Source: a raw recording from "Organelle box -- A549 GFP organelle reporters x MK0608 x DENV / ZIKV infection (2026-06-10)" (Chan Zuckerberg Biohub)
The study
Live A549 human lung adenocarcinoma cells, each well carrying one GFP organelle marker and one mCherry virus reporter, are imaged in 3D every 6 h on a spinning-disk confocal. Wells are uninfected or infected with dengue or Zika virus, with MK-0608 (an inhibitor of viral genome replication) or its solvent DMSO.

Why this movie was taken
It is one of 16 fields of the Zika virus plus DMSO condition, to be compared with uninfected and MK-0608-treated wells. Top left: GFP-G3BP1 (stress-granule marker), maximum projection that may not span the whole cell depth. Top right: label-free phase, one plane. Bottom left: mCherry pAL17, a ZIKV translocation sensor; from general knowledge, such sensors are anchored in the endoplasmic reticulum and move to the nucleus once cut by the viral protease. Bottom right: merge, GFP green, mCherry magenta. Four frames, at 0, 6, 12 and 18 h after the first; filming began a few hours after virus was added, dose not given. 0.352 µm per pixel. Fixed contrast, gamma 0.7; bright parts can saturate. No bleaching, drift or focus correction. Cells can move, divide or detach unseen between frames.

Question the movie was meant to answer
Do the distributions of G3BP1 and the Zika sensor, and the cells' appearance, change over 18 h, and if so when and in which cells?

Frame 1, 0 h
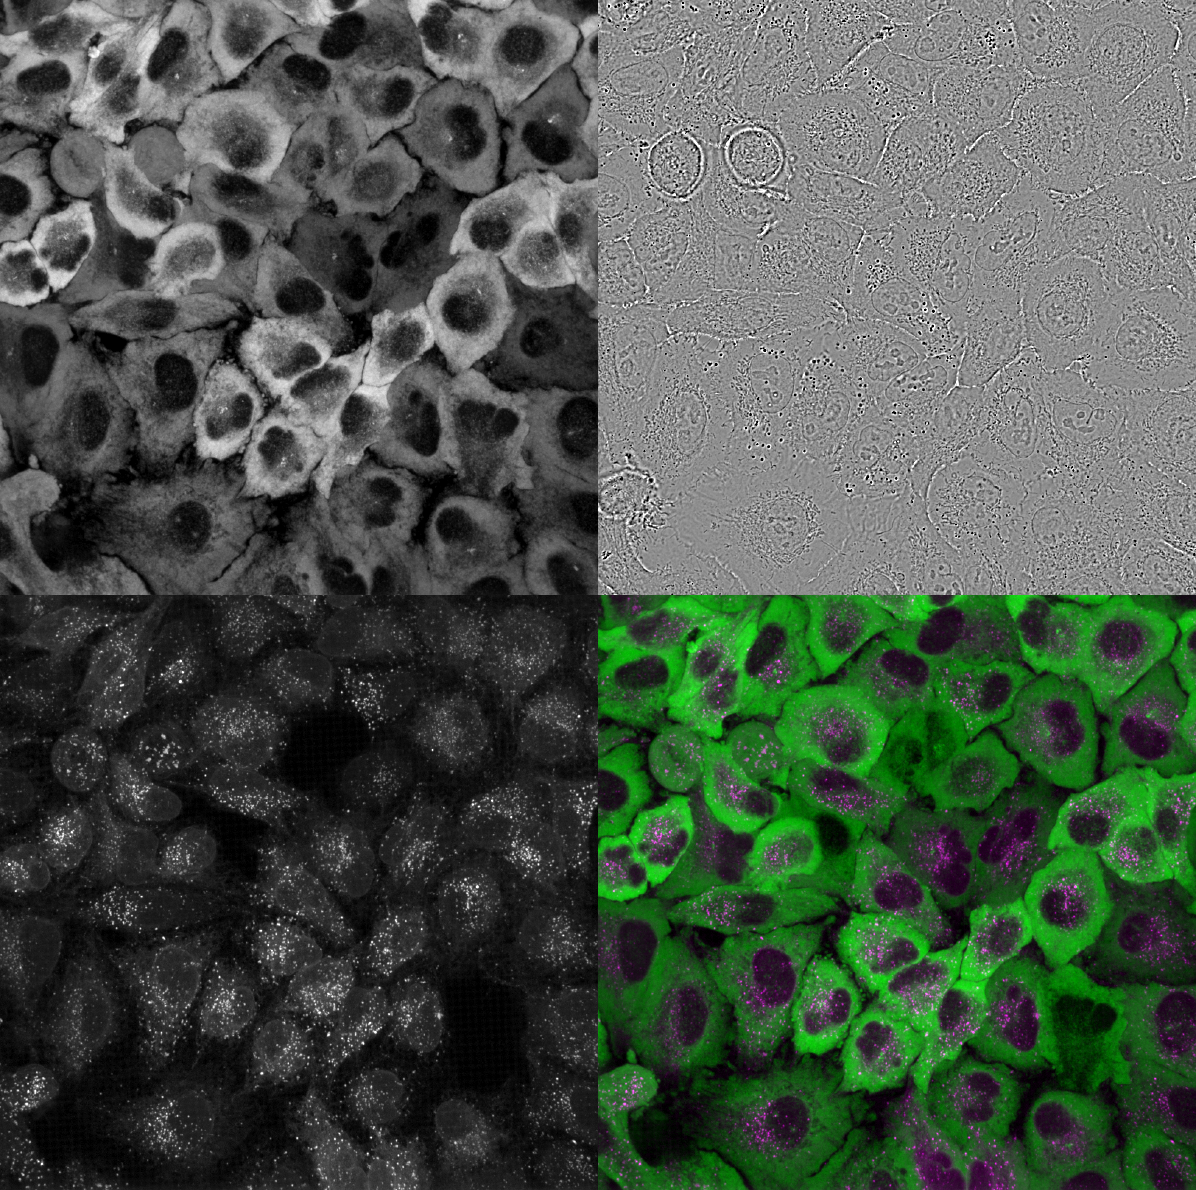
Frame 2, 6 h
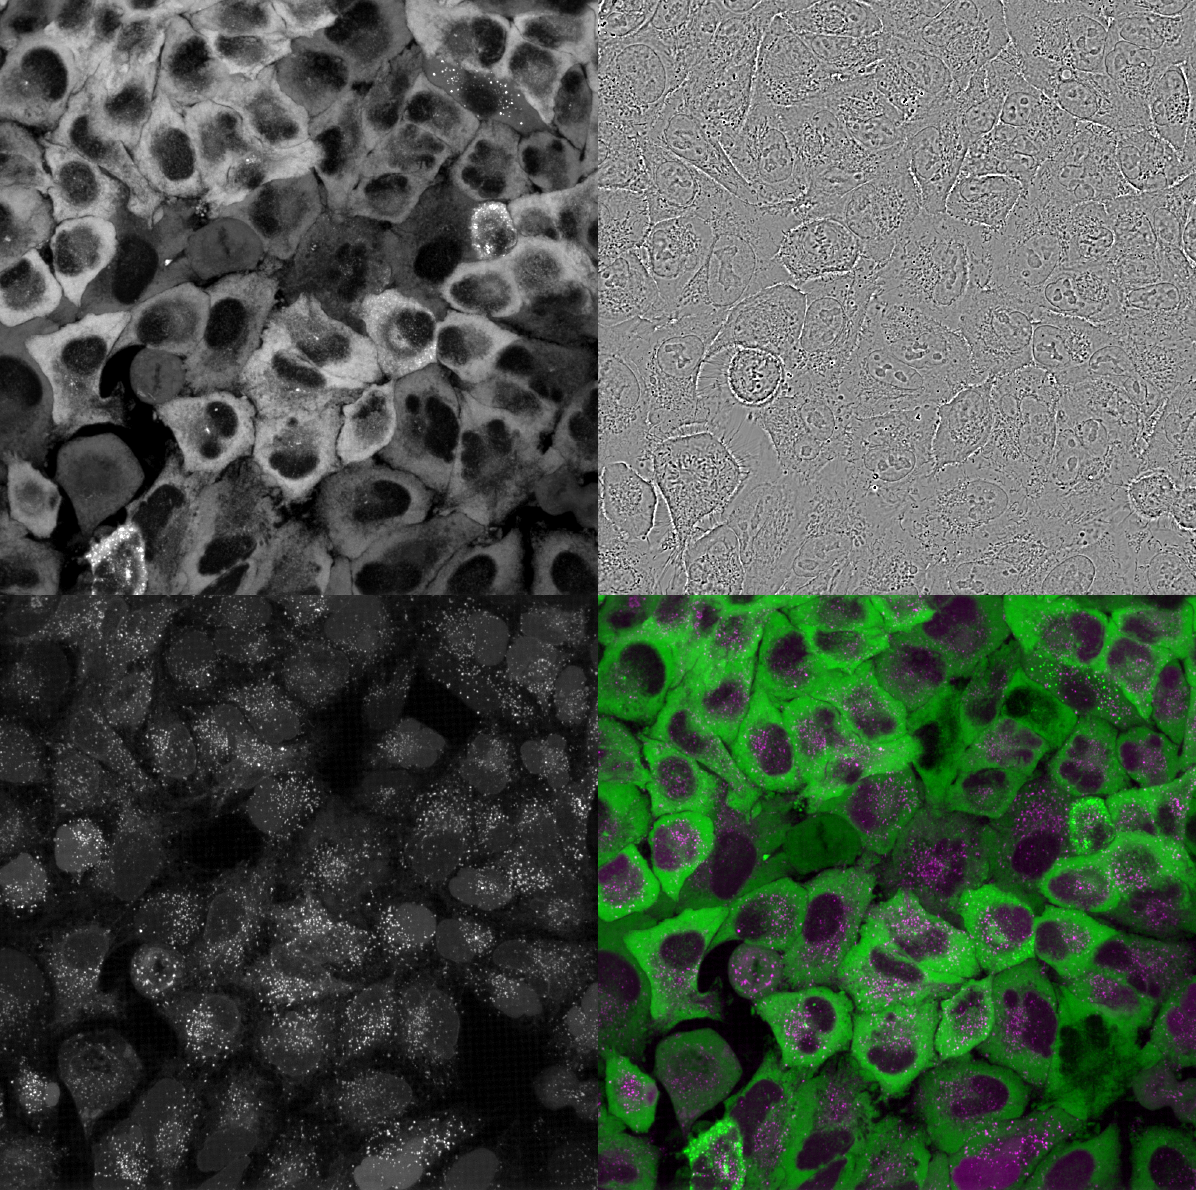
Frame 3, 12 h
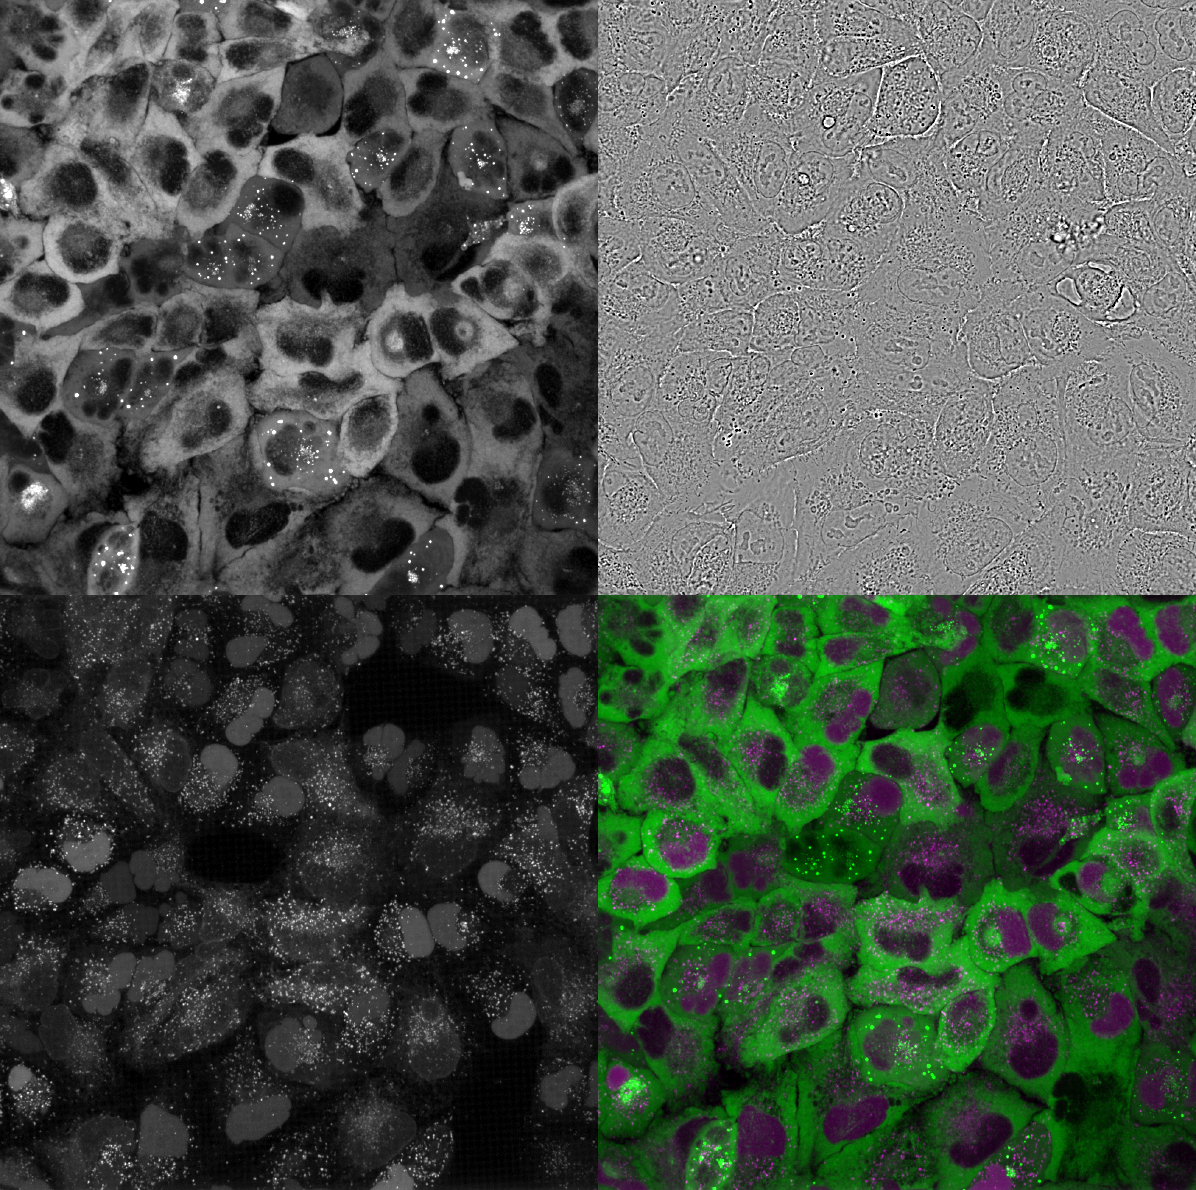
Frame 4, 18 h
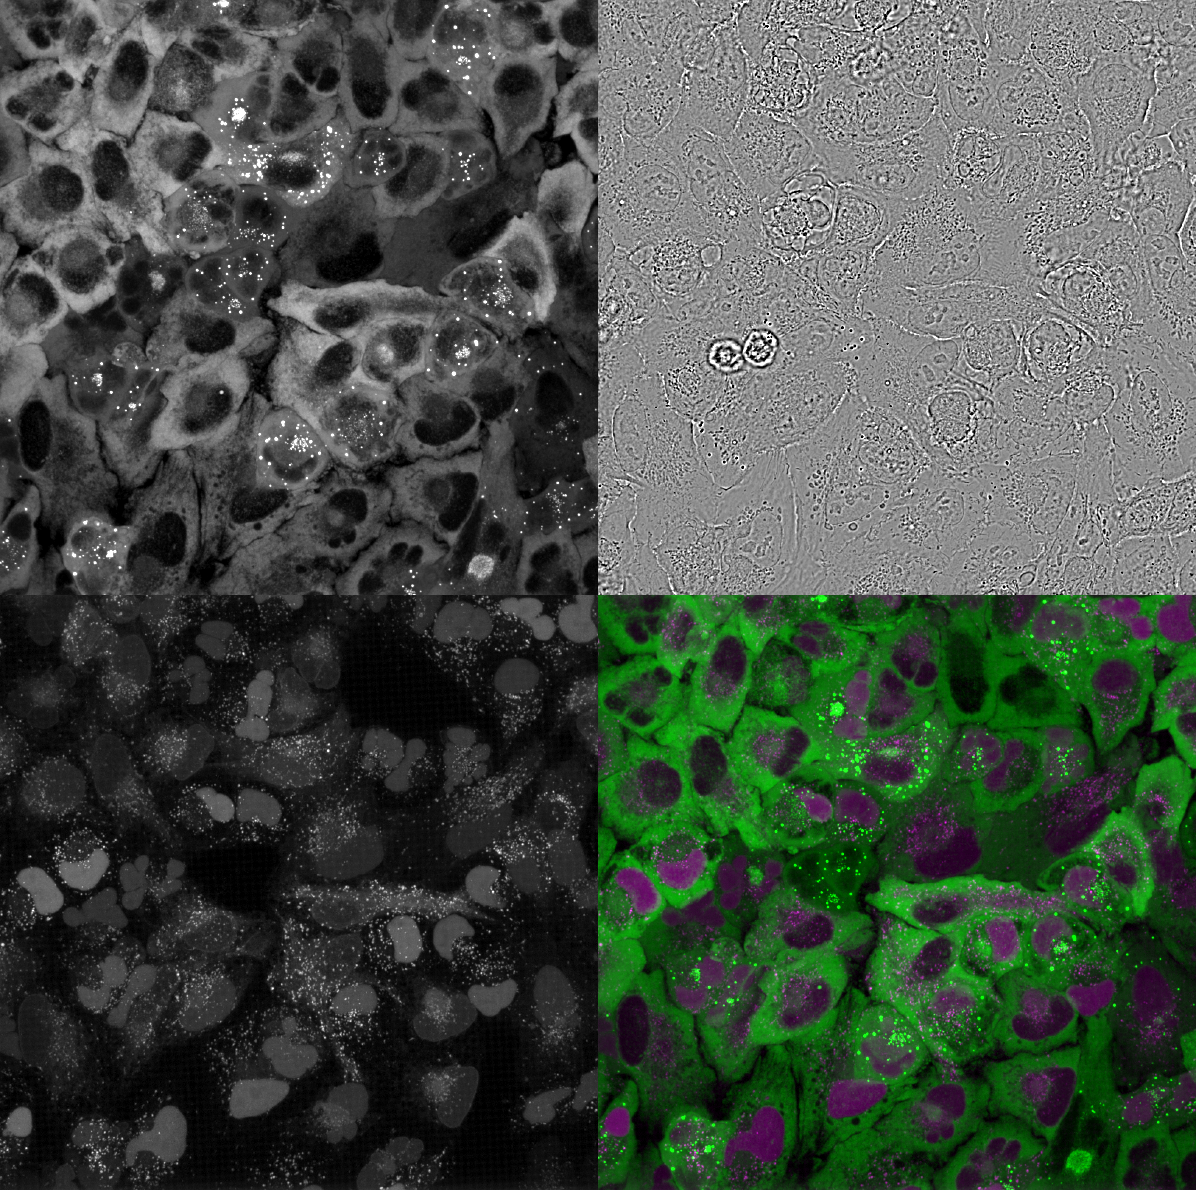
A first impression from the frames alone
Cells caught in mitosis may be followed by granule-bearing progeny. Seen: both cells with a clear metaphase bar at 6 h are replaced at 12 h by cells with condensed G3BP1, while most of the sheet is still diffuse. At 12 h a large round cell near the top centre lacks a clear nuclear shadow, and at 18 h granular cells lie close to its place. The two round cells at 0 h do not obviously leave granular cells at 6 h, before granules became common. Known: translation and the ER are remodelled in mitosis, and intact stress granules are usually hard to form until mitotic exit. Inference: leaving mitosis with viral RNA already present could lower the granule threshold, for example by exposing dsRNA to PKR or restarting translation under stress. Two or three cases could be chance, and identity across 6 h gaps is inferred from position.

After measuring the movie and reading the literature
Granules after cell division: chance not excluded
In four fields of one Zika-infected culture, 4 of 8 cell-division sites held G3BP1 granules six hours later when about 2 would be expected by chance, so a few striking examples do not show that division brings granules on.

The tests this claim needs, short-interval lineage tracking and comparison at matched infection stage, were not done; four frames 6 h apart do not allow the first. What follows is a position-based count in four fields of one Zika+DMSO well.

G3BP1 goes from diffuse to granular across the filming, with the largest rise between 6 and 12 h in 4 of 4 Zika+DMSO fields. At 12 h these have 216-727 strict spots, against 30 in one MK-0608 field and 16 in one uninfected field. The question is whether dividing cells change preferentially.

The two metaphase cells are real. Cell A lacks the mCherry sensor, which serves as a lineage tag. At 12 h two granular, equally mCherry-negative cells lie at its site, so its daughters very probably became granular. A third granular cell beside them has a bright sensor nucleus and is best explained as an undivided neighbour that changed in the same interval. B's progeny are assigned by position only. The suggested third case fails: its site has no granules at 18 h. A large mitotic cell that the reader did not list also leaves none; one at the right edge probably does.

Eight 6 h mitoses were compared with undivided nuclei of the same fields. At 12 h and 32 px, 3 of 4 main-movie sites are granular against 0.6 expected (p=0.012), but this is the field that prompted the idea, and it is 1 of 4 at 25 px. The other three fields give 1 of 4 against 1.39 (p=0.84). Pooled, 4 of 8 against 2.0 (p=0.10). The 18 h counts lean the other way from my reading: 6 of 8 against about 3.4, p about 0.06 by hand from a check. All three 0 h mitoses were below threshold at 6 h, when granules were rare; one C6_1 site reached 6 by 18 h.

I read this as chance overlap with a wave of condensation, at about 80%. That infection stage sets the wave is inferred, not measured: granules were not matched to sensor signal, and A carries no sensor. The timing is ordinary: in A549, Zika-induced PKR-dependent eIF2alpha phosphorylation arises after 12 h and peaks at 24 h post infection. Whether the foci are stress granules or RNase L-dependent bodies cannot be told.

Limits: one well, eight events, mitoses chosen by eye and not blind, 6 h gaps, two daughters per site against one undivided nucleus, and a maximum projection that can overlay neighbouring cells. A moderate effect of mitosis is not excluded. 'Not real' refers to the claimed association, which these counts do not establish; the granules and the divisions themselves are real. I found no paper testing it.

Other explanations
1. Exit from mitosis lowers the granule threshold (about 15%). For: A, B, D and one C6_3 site at 12 h; 6 of 8 sites at 18 h v about 3.4. Against: 4 of 8 sites not granular at 12 h; no excess in the unselected fields at 12 h; the 12 h round cell and two of three 0 h mitoses stay clear to 18 h.
2. Mitosis delays granules (about 5%). For: one C6_1 site goes 0 then 11 and one C6_3 site 0 then 4. Against: A is granular within 6 h.
3. Low GFP-G3BP1 cells, dim like mitotic cells, are easier to score. Weak: dim v bright halves 17 v 14, 28 v 24, 31 v 21, 60 v 63%; matching moves the pooled p from 0.10 to 0.13.
4. Misassigned identity: likely for one of three granular cells beside A and for the top-centre case; unlikely for A's two sensor-negative cells; open for B, D and the other fields.
5. Two daughters at a site may give more granule-bearing cytoplasm per circle than one undivided nucleus, favouring the first reader's idea. Not corrected for.
6. The foci may be RNase L-dependent bodies and not classical stress granules: wild-type A549 form small G3BP1 foci in response to dsRNA. Not testable here.

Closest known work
Nearest opened: PMC10653888 (passages). Same: A549 with Zika; eIF2alpha phosphorylation after 12 h, peaking at 24 h post infection, PKR-dependent. Differs: no G3BP1 live imaging in the passages read, no hit for mitosis. Left as new: only the untested question whether division changes granule timing; no result.
PMC7008361 (passages): dsRNA in wild-type A549 gives small G3BP1-positive RNase L-dependent bodies; different stimulus; none of the returned passages concerns cell division.
PMC6613768 (passages): Zika in Huh7, about 10% of infected cells with TIA-1 granules, fixed cells; none of the returned passages concerns mitosis.
PMC10830107 (passages): Zika and West Nile RNA condense with G3BP1, A549 lines; none of the returned passages concerns mitosis.
PMC13497286 (opened, no term matched; abstract opening only): stress granules differ between RNA viruses.
PMC9640912 (not opened): live ER reporter for dengue.

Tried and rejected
The first spot detector counted cytoplasmic texture (322-436 spots in control fields at 6-18 h, except fewer in D6_0 at 18 h); its percentiles are not used. One run gave no output. The strict detector was chosen from a threshold sweep because it separates Zika from controls; mitosis statistics were run only at that setting, with the >=4 cut-off set by me and three radii, all reported. Mitoses were picked by eye, not blind to outcome; C6_5's 6 h cell at (208,115) is less certain. Undivided nuclei were found automatically and include some false ones.
Needed but not run: blinded lineage tracking at short intervals; matching by sensor signal and infection stage; other wells. The first and last cannot be done with these files; sensor matching was not done before the calls ran out.
Projection: GFP is a maximum projection, so granules of an overlapping cell can be assigned to a site, and granules outside the stack in round cells can be missed. This cannot have made the whole granule signal, which the same projection barely shows in two control fields, but it could alter single counts. Gamma and saturation affect brightness, not the presence of foci. The 6 h gaps are a bigger risk, through identity.

